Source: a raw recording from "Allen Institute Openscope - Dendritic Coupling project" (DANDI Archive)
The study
The authors image layer 2/3 or layer 5 pyramidal neurons in visual cortex of awake head-fixed mice at two depths at once, to ask whether coupling between apical dendrites and cell bodies depends on how well visual input matches predictions. Mice were habituated to Gabor sequences and natural movies whose patterns were violated in later sessions.

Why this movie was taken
It is one of many recordings, here with movies in their habitual forward direction; the excerpt was not chosen for its content. Male mouse 661749 (Cux2-CreERT2;Camk2a-tTA;Ai93, 100 days old), lateromedial visual area. GCaMP6f in layer 2/3 pyramidal neurons brightens when calcium rises with activity. Left: nominal 55 µm, aimed at apical dendrites (may include upper somata); right: nominal 176 µm, aimed at cell bodies. A bright cell can ghost at the same spot in the other panel. Two-photon, 9.5 Hz, 3 raw frames averaged per frame (about 0.3 s), 0 to 50.12 s; motion-corrected and denoised by the authors; fixed contrast set separately per panel; scale not recorded. 'Flower' at 0.7-9.8, 20.8-29.8 and 30.8-39.8 s; 'Touch of Evil' at 10.8-19.8 and 40.8-49.8 s; blank screen between. Recorded running speed is 0 cm/s throughout.

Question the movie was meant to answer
Which structures at each depth change brightness, when relative to the movies and blanks, and do the two planes change together?

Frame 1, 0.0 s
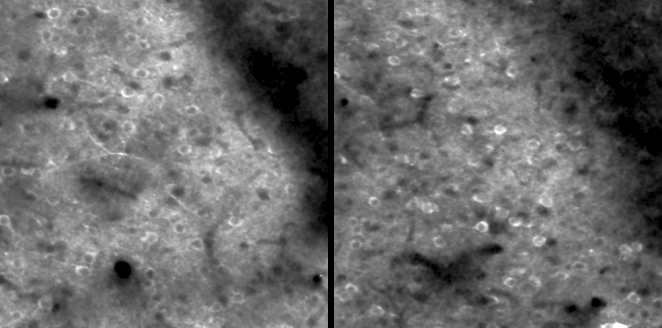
Layer 2/3 pyramidal neurons of visual cortex receive feedforward input mainly near their cell bodies and basal dendrites, while much feedback from higher areas arrives on apical tufts in layer 1. Depolarization and spikes open voltage-gated calcium channels (NMDA receptors add calcium in dendrites), and GCaMP6f brightens within tens to hundreds of milliseconds, then fades as calcium is pumped out. The experiment imposes familiar movies and asks whether the apical and somatic planes respond together.

At this moment, in the blank just before "Flower", the network looks mostly quiet, though one frame gives no baseline. In the deeper plane most somata are dim rings, because the sensor fills the cytoplasm but is largely excluded from the nucleus; a few brighter ones may be active or simply express more sensor. The shallow plane also holds many such rings, so it evidently samples upper somata as well as dendrites. In the close-up, a thin branching process, probably a dendrite, stands out from the diffuse neuropil of unresolved dendrites and axons. Blood vessels carry no sensor and look dark; the broad dark band crossing both planes is probably the shadow of a large surface vessel, so weak signal there does not mean silent neurons.

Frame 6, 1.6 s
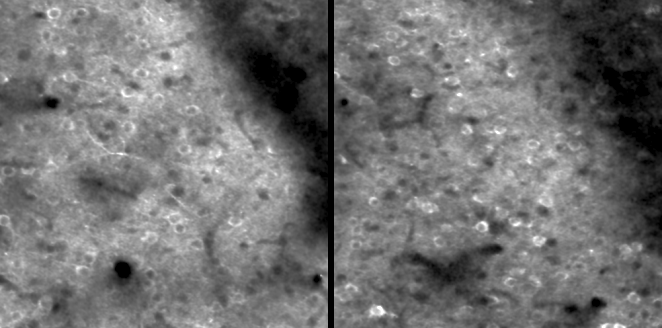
The start of "Flower" at 0.7 s does not make most layer 2/3 somata fire, but the diffuse neuropil of both planes brightens together, by about 4-5% between 0.6 and 1.6 s. Neuropil pools calcium from many unresolved dendrites and axons, so this may be a widespread synaptic response to the movie. A change in brain state, or a whole-field imaging fluctuation, could contribute.

Against this background, single neurons change independently. In the deeper plane, a soma near the centre that was bright in the first frame is back to baseline by 0.6 s, before the movie, so this is probably calcium being cleared after an earlier spike burst. Another deep soma, in the lower left, goes from inconspicuous to very bright within one frame interval at 1.6 s, about 0.9 s into "Flower". Such a fast rise fits a burst of spikes opening voltage-gated calcium channels. The delay could mean it was driven by a particular feature in the movie, but a single event could equally be spontaneous.

The apical plane shows no matching flash at that spot, and its long thin process changes only as much as its surroundings. The planes share a diffuse rise, but no cell shows a somatic and an apical event together.

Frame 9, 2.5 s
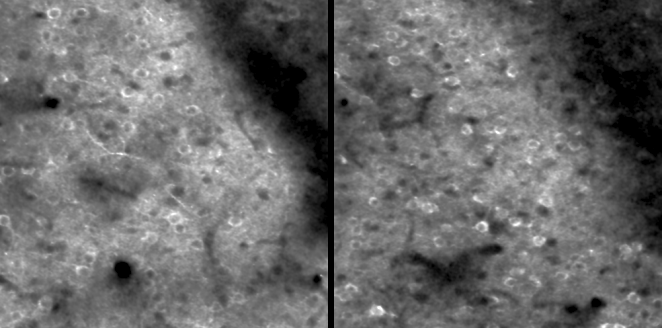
Sparse, brief firing continues during "Flower", and now the shallow plane joins in with a cell body rather than a dendrite. A ring-shaped upper soma right of centre in that plane brightens sharply between 1.6 and 1.9 s, then partly fades by 2.5 s. Its cytoplasm lights up around a still darker nucleus, along with short stubs that are probably the bases of its dendrites, so this is most likely a short spike burst. The fast rise and slower fall fit calcium entering through voltage-gated channels, then being pumped out and released by GCaMP6f.

The lower-left deep soma peaks at about 1.9 s and then declines, so its burst was also brief. The two transients overlap, but they lie in different places and neither has a matching change in the other plane. They are probably two separate neurons, not apical-somatic coupling in one. The long shallow processes remain steady, with no clear dendritic event.

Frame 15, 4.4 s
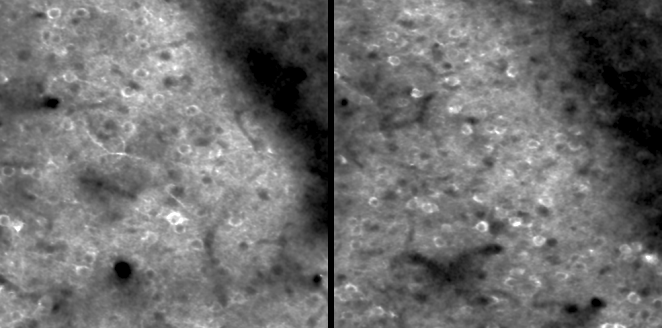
Individual layer 2/3 neurons are firing in repeated or longer bouts at scattered times during "Flower". The upper soma that flashed earlier in the shallow plane surges again by 3.2 s, much more strongly, stays bright through 4.1 s and fades by 4.4 s. Calcium fills its cytoplasm and tapering dendrite bases, leaving a small dark nucleus. This probably reflects sustained or repeated spiking, although the display saturates and could hide a gradual decay. The nearby thin process barely changes, so it either belongs to another cell or was not strongly invaded.

The lower-left deep soma flares again at 2.8 s and fades by 3.5 s, so my "brief burst" was really the first of at least two. Other neurons then take over: deep somata brighten right of centre around 3.5-3.8 s and at the right edge from 4.1 s, and a triangular shallow soma at the left edge lights up by 4.4 s. None has a clear counterpart in the other plane, so the overlapping activity still looks like separate cells, possibly tuned to different movie moments.

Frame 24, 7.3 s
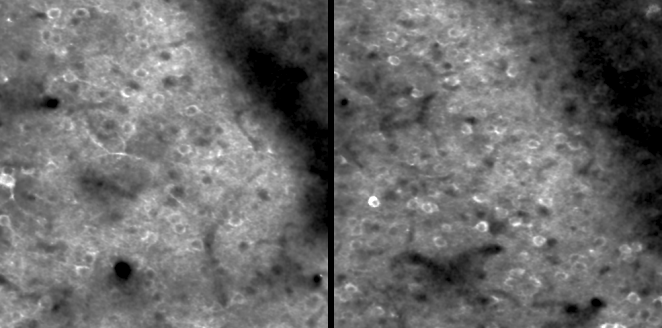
Firing keeps passing between different layer 2/3 neurons during "Flower", and one active cell now shows calcium in its dendrite as well as its soma. By 6.9 s a soma at the left edge of the shallow plane brightens, and it is stronger at 7.3 s, together with a thin process running from its base. Spikes propagating back into the dendrite could explain this, though local synaptic input could contribute and 0.3 s frames cannot show which rose first. Because this plane cuts through the soma, it is not evidence of apical tuft activity.

The triangular shallow soma stays bright until about 5.7 s, then fades by 6.3 s. In the deeper plane, one upper-left soma is active from about 5.0 to 6.3 s, while another right of centre flashes near 5.0 s and soon fades. A deep soma at left brightens by 6.9 s, alongside the shallow cell but laterally offset, so these are probably two neurons that happen to overlap or share a drive. The long branching process remains steady.

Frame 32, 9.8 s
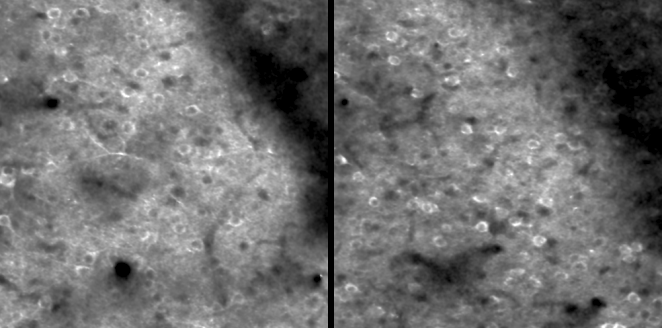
Activity keeps moving between individual layer 2/3 neurons to the end of "Flower". A deep soma at the left edge is near baseline at 7.9 s, very bright by 8.2 s, strongest around 8.5 s, and mostly faded by 9.8 s. Its tapered dendrite base lights up too, so calcium probably rose with a spike burst that invaded the proximal dendrite. The fade over about a second fits calcium clearance once firing slows.

The two cells active at 7.3 s now part ways, which argues against one shared drive. The deep left soma falls to a ring by 8.2 s and stays there. The shallow left-edge soma and its process fade more slowly, until about 8.5 s, then brighten again from 9.1 s and are still bright at 9.8 s, so this neuron fires a second bout late in "Flower". The deep left-edge burst has no shallow match.

At 9.8 s a few deep somata on the left brighten, and a shallow soma beyond the large vessel begins to fill with calcium. This coincides with the movie's end, but one frame cannot distinguish an offset response from late "Flower" or spontaneous firing. The long shallow process stays steady.

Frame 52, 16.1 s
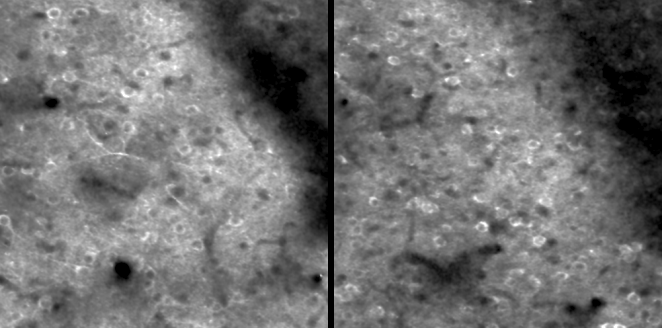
Movie offset and onset each engage a few layer 2/3 neurons, and most others stay quiet. The shallow soma beyond the large vessel is brightest at 10.1 s, in the blank about 0.3 s after "Flower" ends, and mostly dim by 10.7 s, so it fired briefly around movie offset. The shallow left-edge soma has also faded by then. "Touch of Evil" begins at 10.8 s, and a compact deep soma saturates at 11.3 s and is dim by 12.0 s. One soma in a tight deep cluster brightens at 12.0-12.3 s and fades over a second or two while its neighbours change little. The left-edge soma that burst near 8.5 s brightens more weakly at 12.6 s, so its firing may not be specific to "Flower".

The strongest event is in the shallow plane, where a soma near the bottom fires twice. It brightens at 12.3 s, partly fades, then fills with calcium along with a short dendrite base by 13.9 s and declines over the next two seconds. The deep plane shows no matching soma.

The neuropil of both planes swells together from about 13 s, peaks near 14.2 s and subsides by 15.4 s. In V1, neuropil activity is known to be coherent over at least 200 µm [PMC5519560], so this is probably network-wide synaptic activity and not coupling within single cells. The long shallow process stays steady.

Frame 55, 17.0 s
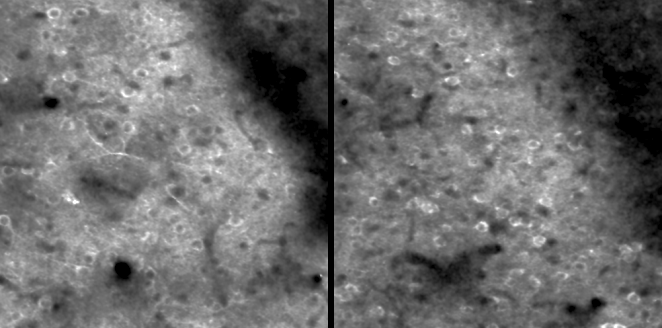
Most layer 2/3 neurons stay near baseline through this stretch of "Touch of Evil", until one small structure in the shallow plane becomes strongly active. It shows at most a faint hint at 16.7 s and is very bright by 17.0 s, about 6 s into the movie, so calcium rose within roughly one frame interval.

Unlike the earlier ring-shaped somata, this structure lights up as a compact, lumpy cluster with no clear dark nucleus. It could be a knot of dendritic branches, such as an apical bifurcation, making it the best candidate so far for a dendritic event. The edge of an upper soma, or its dendrite base cut at an angle, remains possible. Back-propagating spikes or local NMDA-receptor and calcium-channel activity could each produce such a rise.

The tight cluster of deep somata near the matching position stays steady, so there is neither visible somatic coupling nor an obvious ghost source, although the parent soma may lie outside both planes. The long branching process is also unchanged.

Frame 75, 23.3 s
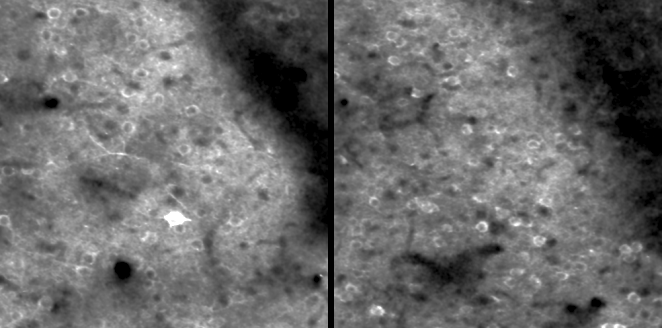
The second showing of "Flower" gives the first hint that some of this firing is locked to the movie. The lower-left deep soma goes from a ring to very bright at 21.7 s, about 0.9 s after onset, as in the first showing. It dips by 22.4 s, flares again at 22.7-23.0 s and is fading at 23.3 s, so even its pair of bursts recurs. The shallow soma right of centre, apparently the one that surged at 3.2 s, is a modestly brightened ring at 22.7 s and filled with calcium by 23.0 s, out into its tapering dendrite bases; both surges come 2.2-2.5 s after "Flower" begins. Two repeats cannot exclude coincidence, but recurring visual features now explain these bursts better than purely spontaneous firing.

Activity was sparse before that. The lumpy shallow structure is quiet by 18.0 s. The neuropil of both planes sinks together to a low near 19.9 s, and the shallow soma beyond the large vessel does not fire when "Touch of Evil" ends, unlike after "Flower". An upper-left deep soma flashes in the blank at 20.5 s, another deep soma near the top at 21.1 s, and the neuropil recovers in both planes as "Flower" starts.

The shallow surge has no clear deep counterpart, and the adjacent thin process stays steady, so shared stimulus timing probably links these cells.

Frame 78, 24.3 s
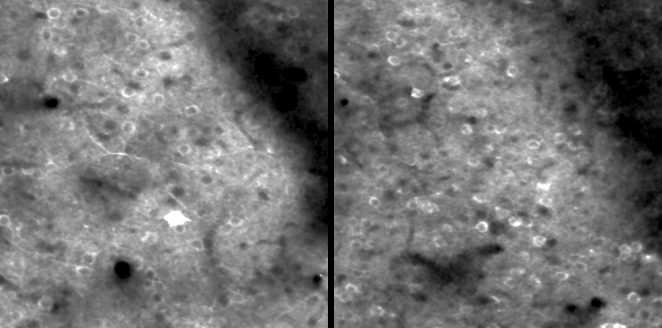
The repeat of "Flower" is now reproducing part of an earlier firing sequence, which strengthens the case for movie-locked responses in some layer 2/3 neurons. The lower-left deep soma fades back to a ring by about 24.0 s, while the shallow soma stays filled with calcium for more than a second, much like its first surge. Repeated spiking probably sustains it, though saturation hides its detailed time course.

At 24.3 s, about 3.5 s into the movie, a small deep structure near the right edge brightens at the very spot that lit up 3.4 s into the first showing, so this is probably the same cell responding again. A compact deep structure right of centre and an upper-left deep soma also brighten at 24.3 s. The compact one did not respond at this point of the first showing. It lacks a clear nucleus and sits above a steady soma, so it may be a soma edge or a dendrite.

None has a clear shallow counterpart. The neuropil, however, begins to brighten in both planes together from about 24 s, so a wider network event is starting, and shared drive remains likelier than coupling within one cell.

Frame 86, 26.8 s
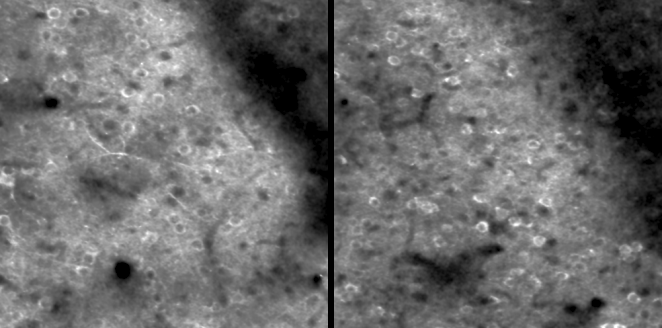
The second "Flower" now drives a group of layer 2/3 neurons almost together, along with the largest neuropil rise so far. In the deeper plane, one upper soma and another nearer the centre brighten by 24.6 s. By 25.2 s the first has faded while the second persists, joined by at least four more somata among steady neighbours; nearly all are dim by 26.5 s. Neuropil in both planes rises by 5-6% and peaks at 24.9 s. Shared input at one movie moment, local excitation or a brief change in brain state could explain this.

The shallow plane supports movie locking. A triangular left-edge soma is bright from 24.6 to 25.2 s, and another lights up with its process at 26.8 s, both repeating earlier responses. The central deep soma had also fired about 4 s into the first showing.

This is also the best evidence yet for dendrites. A small shallow structure almost directly above the central deep soma brightens at 24.6-25.2 s while that soma is active, too strongly for the usual faint ghost. It could be that cell's apical dendrite, but it was silent when the soma fired at 4.7 s. At 25.5-25.8 s several thin shallow segments near it, including one limb of the long branching process, brighten by 10-35% and fade within a frame or two, probably a local dendritic event.

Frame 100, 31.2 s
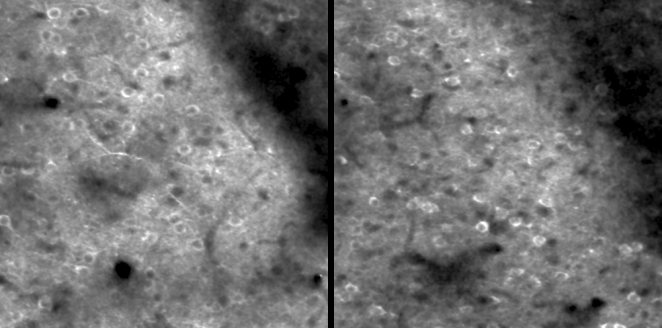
Layer 2/3 firing thins out again late in the second "Flower", with one shallow neuron doing most of the visible work. The left-edge soma already active at 26.8 s fills with more calcium by 27.1-27.4 s, falls back toward a ring by 28.4 s, surges again at 29.0 s and is dim by 29.6 s. The process below it brightens and fades with the soma, so back-propagating spikes in two bursts are the simplest explanation, though local input could add. The bursts come about 6.3 and 8.2 s into "Flower"; in the first showing this cell also fired twice, near 6.5 s and from 8.4 to 9.1 s, so the pair recurs with some jitter in the second burst.

The shallow soma beyond the large vessel starts to brighten at 29.9 s, as the blank begins, is very bright at 30.3-30.6 s and mostly faded by 31.2 s. It did the same as the first "Flower" ended, which favours an offset response, or a lagged response to the final scene, over chance. When the third "Flower" begins at 30.8 s, only a slight neuropil rise appears in both planes by 31.2 s, with no group of somata firing. The deep plane stays mostly quiet, with no clear counterpart to either shallow cell, and the long shallow process is steady.

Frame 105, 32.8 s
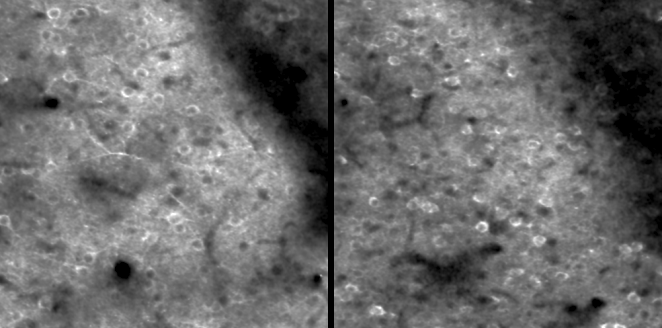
The third "Flower" re-engages the same two layer 2/3 neurons that opened the first showing, which is the strongest evidence so far that their firing follows the movie. The lower-left deep soma and the shallow soma right of centre both go from rings to bright between 31.5 and 31.8 s, about 1 s after onset. That closely matches their first responses at 0.9-1.2 s. Both are probably driven by visual input early in the movie, perhaps by different features.

The shallow soma peaks at 32.2 s, with calcium filling its cytoplasm and dendrite bases, and is back to a modestly bright ring by 32.8 s. The deep soma stays bright through 32.2 s, then also fades, so both probably fired short bursts.

The planes change together here, but the somata lie far apart and neither has a match in the other plane. This is shared timing between neurons, not coupling within one. The thin process beside the shallow soma and the long branching one stay steady.

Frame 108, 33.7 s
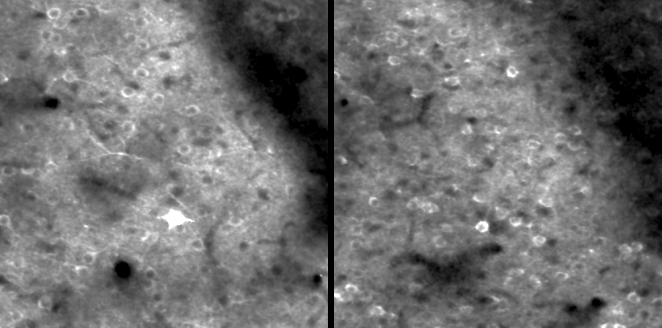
The shallow soma right of centre surges again, making this the strongest case for movie-locked firing in the recording. It sits near baseline at 33.1 s, its cytoplasm and dendrite bases light up around a dark nucleus at 33.4 s, and the whole soma saturates at 33.7 s. That is about 2.6-2.9 s into "Flower", close to both earlier surges, and the weaker-then-stronger pair of events matches the first showing. A recurring visual drive probably evokes spike bursts at two moments, the second heavier, with calcium summing as spikes accumulate. The thin process beside it stays flat even now, so it most likely belongs to another cell.

In the deeper plane, a central soma already bright peaks at 33.4 s, and an upper soma brightens through 33.7 s. Both lie away from the shallow cell, and the deep structures at its matching spot stay steady. Shared timing therefore still fits better than visible coupling. The lower-left deep soma keeps fading, with no clear second flare.

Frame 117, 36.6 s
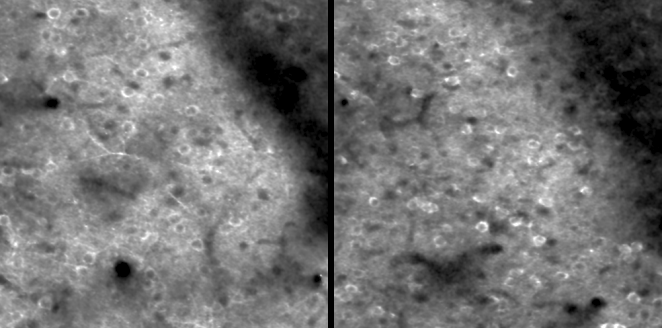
The third "Flower" continues to recruit layer 2/3 neurons in a familiar order, but the responses differ in strength. The shallow soma right of centre stays saturated until 34.4 s, shows its dark nucleus again by 34.7 s and is near baseline by 35.6 s, so firing has probably dropped and calcium is being cleared. The triangular left-edge soma apparently follows: it brightens at 34.7 s, is filled at 35.0-35.3 s, half faded by 35.9 s and largely gone by 36.6 s. That is slightly later into the movie and briefer than before, so its drive recurs but its spike output probably varies.

In the deeper plane, the small structure near the right edge brightens again and peaks at 34.4 s, 3.6 s into the movie. It has now fired 3.4-3.7 s into all three showings, which makes it one of the most repeatable deep responses. A soma near the vessel shadow flashes at 34.7 s, but did not do so at this point before. The larger deep group of the second "Flower" does not return, and the neuropil lacks its large shared rise at that movie moment. That group event therefore depended on something besides the movie, such as brain state. Neither shallow cell has a deep counterpart, and the long branching process stays steady.

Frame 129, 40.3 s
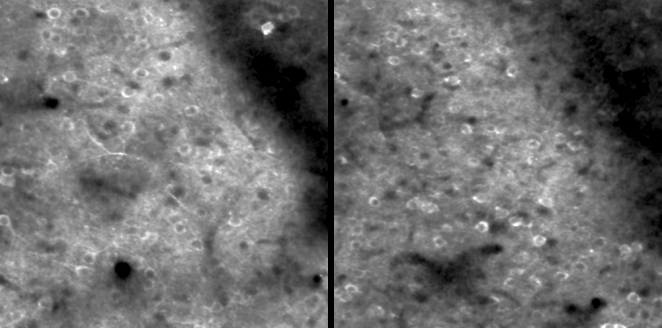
A shallow left-edge neuron fires at two reproducible moments of "Flower". Its soma is bright at 37.2 s and dim at 37.8 s, then rises again from 38.5 s, is strongest at about 39.1-39.7 s and has faded by 40.3 s. These bursts, about 6.4 and 8.3 s into the movie, resemble its pairs in both earlier showings, so the late burst looks movie-locked, although its exact time shifts. The process below the soma brightens most clearly with the second burst, as expected if spikes propagate back into it.

At 40.0 s, about 0.2 s into the blank, the shallow soma beyond the large vessel goes from inconspicuous to saturated, and is strongest at 40.3 s. It has now fired as all three "Flower" showings ended, but not when "Touch of Evil" ended. A response to the end of "Flower", or to its final scene, is now likelier than spontaneous firing.

In the deeper plane, a soma right of centre is bright around 36.9 s and weakly active again near 39 s, and one at the top edge flares at 37.5-37.8 s. Neither shallow cell has a deep match. The neuropil of both planes rises together, with peaks near 36.6 and 39.1 s, so network-wide activity is high late in this showing. The long branching process stays steady.

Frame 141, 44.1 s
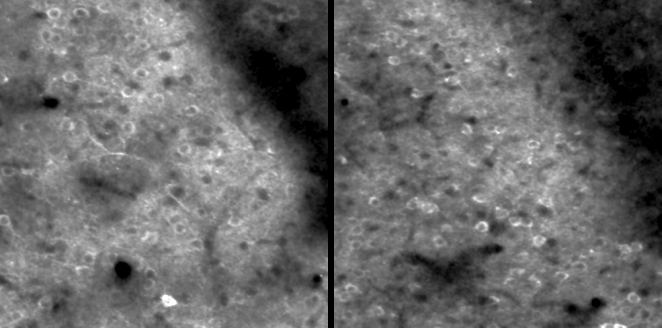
The second "Touch of Evil", starting at 40.8 s, again engages only a few layer 2/3 neurons, each briefly. The clearest is a shallow soma near the bottom: only slightly raised at 42.9 s, it is bright at 43.5 s and filled with calcium at 43.8-44.1 s. It lies exactly where the strongest event of the first showing occurred, and both peak about 3 s into the movie, so this is probably one neuron driven by a recurring feature. Its weaker earlier burst from the first showing does not return.

The soma beyond the large vessel, still bright at 41.0 s, has dimmed by 41.6 s, so its firing after "Flower" was short. An upper-left shallow soma is active at 41.0-41.6 s. The neuropil of both planes rises slightly just after movie onset, peaks at 41.3 s, then declines.

Two left-side deep somata are active around 41.9-42.2 s. A lumpy shallow structure lights up at 42.2 s, fills into a solid body with a short process by 42.6 s and is back to baseline by 42.9 s. That shape is more like a soma and its dendrite base than a knot of dendrites, and it lies far from both deep cells, so shared input is likelier than coupling. The earlier response in the tight deep cluster does not clearly return, and the long branching process stays steady.

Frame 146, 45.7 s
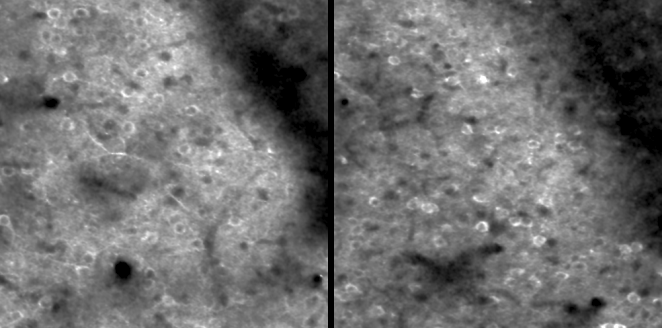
Layer 2/3 falls into its quietest moment of the recording in mid-"Touch of Evil", then recovers. The neuropil of both planes declines together from 41.3 s to a low at 44.8 s, some 6-8% below, and rebounds within about 0.6 s. The low point was not seen at this time in the first showing, so it is probably a network or brain-state change and not a movie response; the recorded running speed stays at zero, so it is not locomotion. The shallow neuron near the bottom stops firing during this lull. Its soma is saturated at 44.1 s, clearly dimmer by 44.4 s and down to about half again its resting level by 44.8 s, so spiking probably ended abruptly, leaving calcium to be pumped out and GCaMP6f to release it.

As the neuropil recovers, a compact structure near the top of the deep plane brightens at 45.4 s and flares at 45.7 s. It shows no dark nucleus, so it could be a soma edge, a filled soma or a dendrite, probably loaded by a spike burst. The same spot brightened more weakly at 15.8 s, also about 5 s into "Touch of Evil", so this may be a recurring movie response. The matching shallow spot is unchanged, and the long branching process stays steady.

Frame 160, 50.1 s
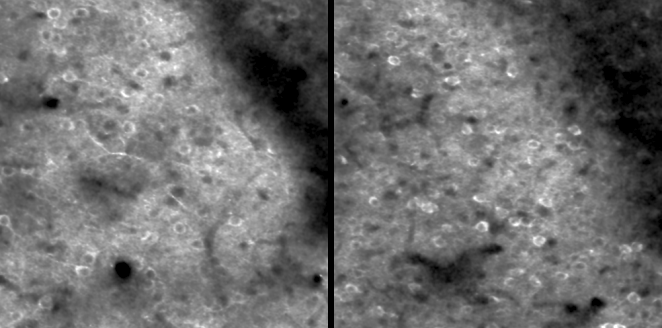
Layer 2/3 neurons keep firing singly or in loose pairs to the end of "Touch of Evil". The compact deep structure has largely faded by 46.6 s, so its calcium load was brief. A diffuse shallow structure at the left brightens and fades between 45.7 and 46.3 s, and a soma at the deep plane's bottom edge at 46.3 s. One of two adjoining deep somata brightens modestly at 47.3 s, and a small structure beside them flares at 47.9 s and is gone by 48.5 s.

A shallow soma beside the vessel at lower left, with its thin process, brightens at 48.5-48.9 s and is close to baseline by 49.2 s, with a small rebound at 49.5 s, probably a short spike burst; the matching deep spot does not change. A deep soma near the vessel shadow is very bright from 48.9 s, peaking at 49.2 s, and a second, far away, follows at 49.5 s. Both have dimmed by 50.1 s. They fired before the movie ended and in sequence, so shared visual drive is possible but not shown. Neuropil in both planes is also raised at 48.9-49.5 s.

In the single frame 0.3 s into the blank, the soma beyond the large vessel stays dim, whereas it was already bright by then after "Flower"; its response may therefore be specific to that movie. The long branching process stays steady.

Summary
Layer 2/3 pyramidal neurons combine feedforward input near the soma with feedback arriving on apical tufts. Spikes and dendritic depolarization admit calcium, which GCaMP6f reports. Here firing stayed sparse: neurons fired brief bursts singly or in small groups, as in V1, where natural movies evoke sparse episodes that keep their time but vary in strength [PMC8397750]. "Flower" evoked repeatable timing in all three showings. A lower-left deep soma responded about 1 s in (1.6, 21.7 and 31.8 s), a shallow soma right of centre filled with calcium 2.2-2.9 s in (3.2, 23.0 and 33.7 s), and a deep structure at the right edge peaked 3.5-3.7 s in (4.4, 24.3 and 34.4 s). A shallow left-edge soma and its process fired twice late in each, and a soma beyond the large vessel fired as each ended. In "Touch of Evil", one shallow soma peaked about 3 s in both times (13.9 and 43.8 s). Beneath these bursts, the neuropil of both planes rose and fell together by several per cent. Several deep somata brightened together only at 24.6-25.2 s, during one of the largest neuropil rises.

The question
This movie answers it partly. Mainly somata changed in both planes, often at recurring movie times. The planes do change together at the level of neuropil (correlation about 0.98), with a small rise within about a second of all five movie onsets in the deeper plane and four in the shallow one. The larger swings did not repeat between showings, so they more likely reflect brain state than movie content. Crosstalk of 5-10% is too weak to explain this, though a whole-field imaging fluctuation may contribute.

Paired events in single cells were rare. The best candidate is a shallow structure almost directly above a central deep soma, both active at 24.6-25.2 s, but that structure was silent when the soma fired at 4.7 s. Thin shallow segments, including one limb of the otherwise steady branching process, brightened at 25.5-25.8 s. No dendrite was traced to a deep soma, the shallow plane contained many upper somata, and 0.3 s frames hide which compartment leads. All movies ran forward, so prediction mismatch is untested.

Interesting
First, the shallow soma right of centre fired a weaker, then a stronger burst in the first and third "Flower" showings, while the second clearly showed only the stronger one. It may detect two related features, or the first may prime the second. I am confident of the timing, not the cause. Shuffling or isolating movie segments would separate these.

Second, the shallow soma beyond the large vessel began firing within about 0.2 s of the end of all three "Flower" showings (peaks at 10.1, 30.3 and 40.3 s), but not when "Touch of Evil" ended at 19.8 s. It may respond to offset after that movie, or to its final scene. My confidence in the association is moderate to high; ending the movie early would test the cause.

Third, the group event at 24.6-25.2 s did not recur at the same point of the third "Flower", although single cells did. The movie may set which neurons can fire, while brain state sets how many join. My confidence is low; more repeats with pupil tracking would help.

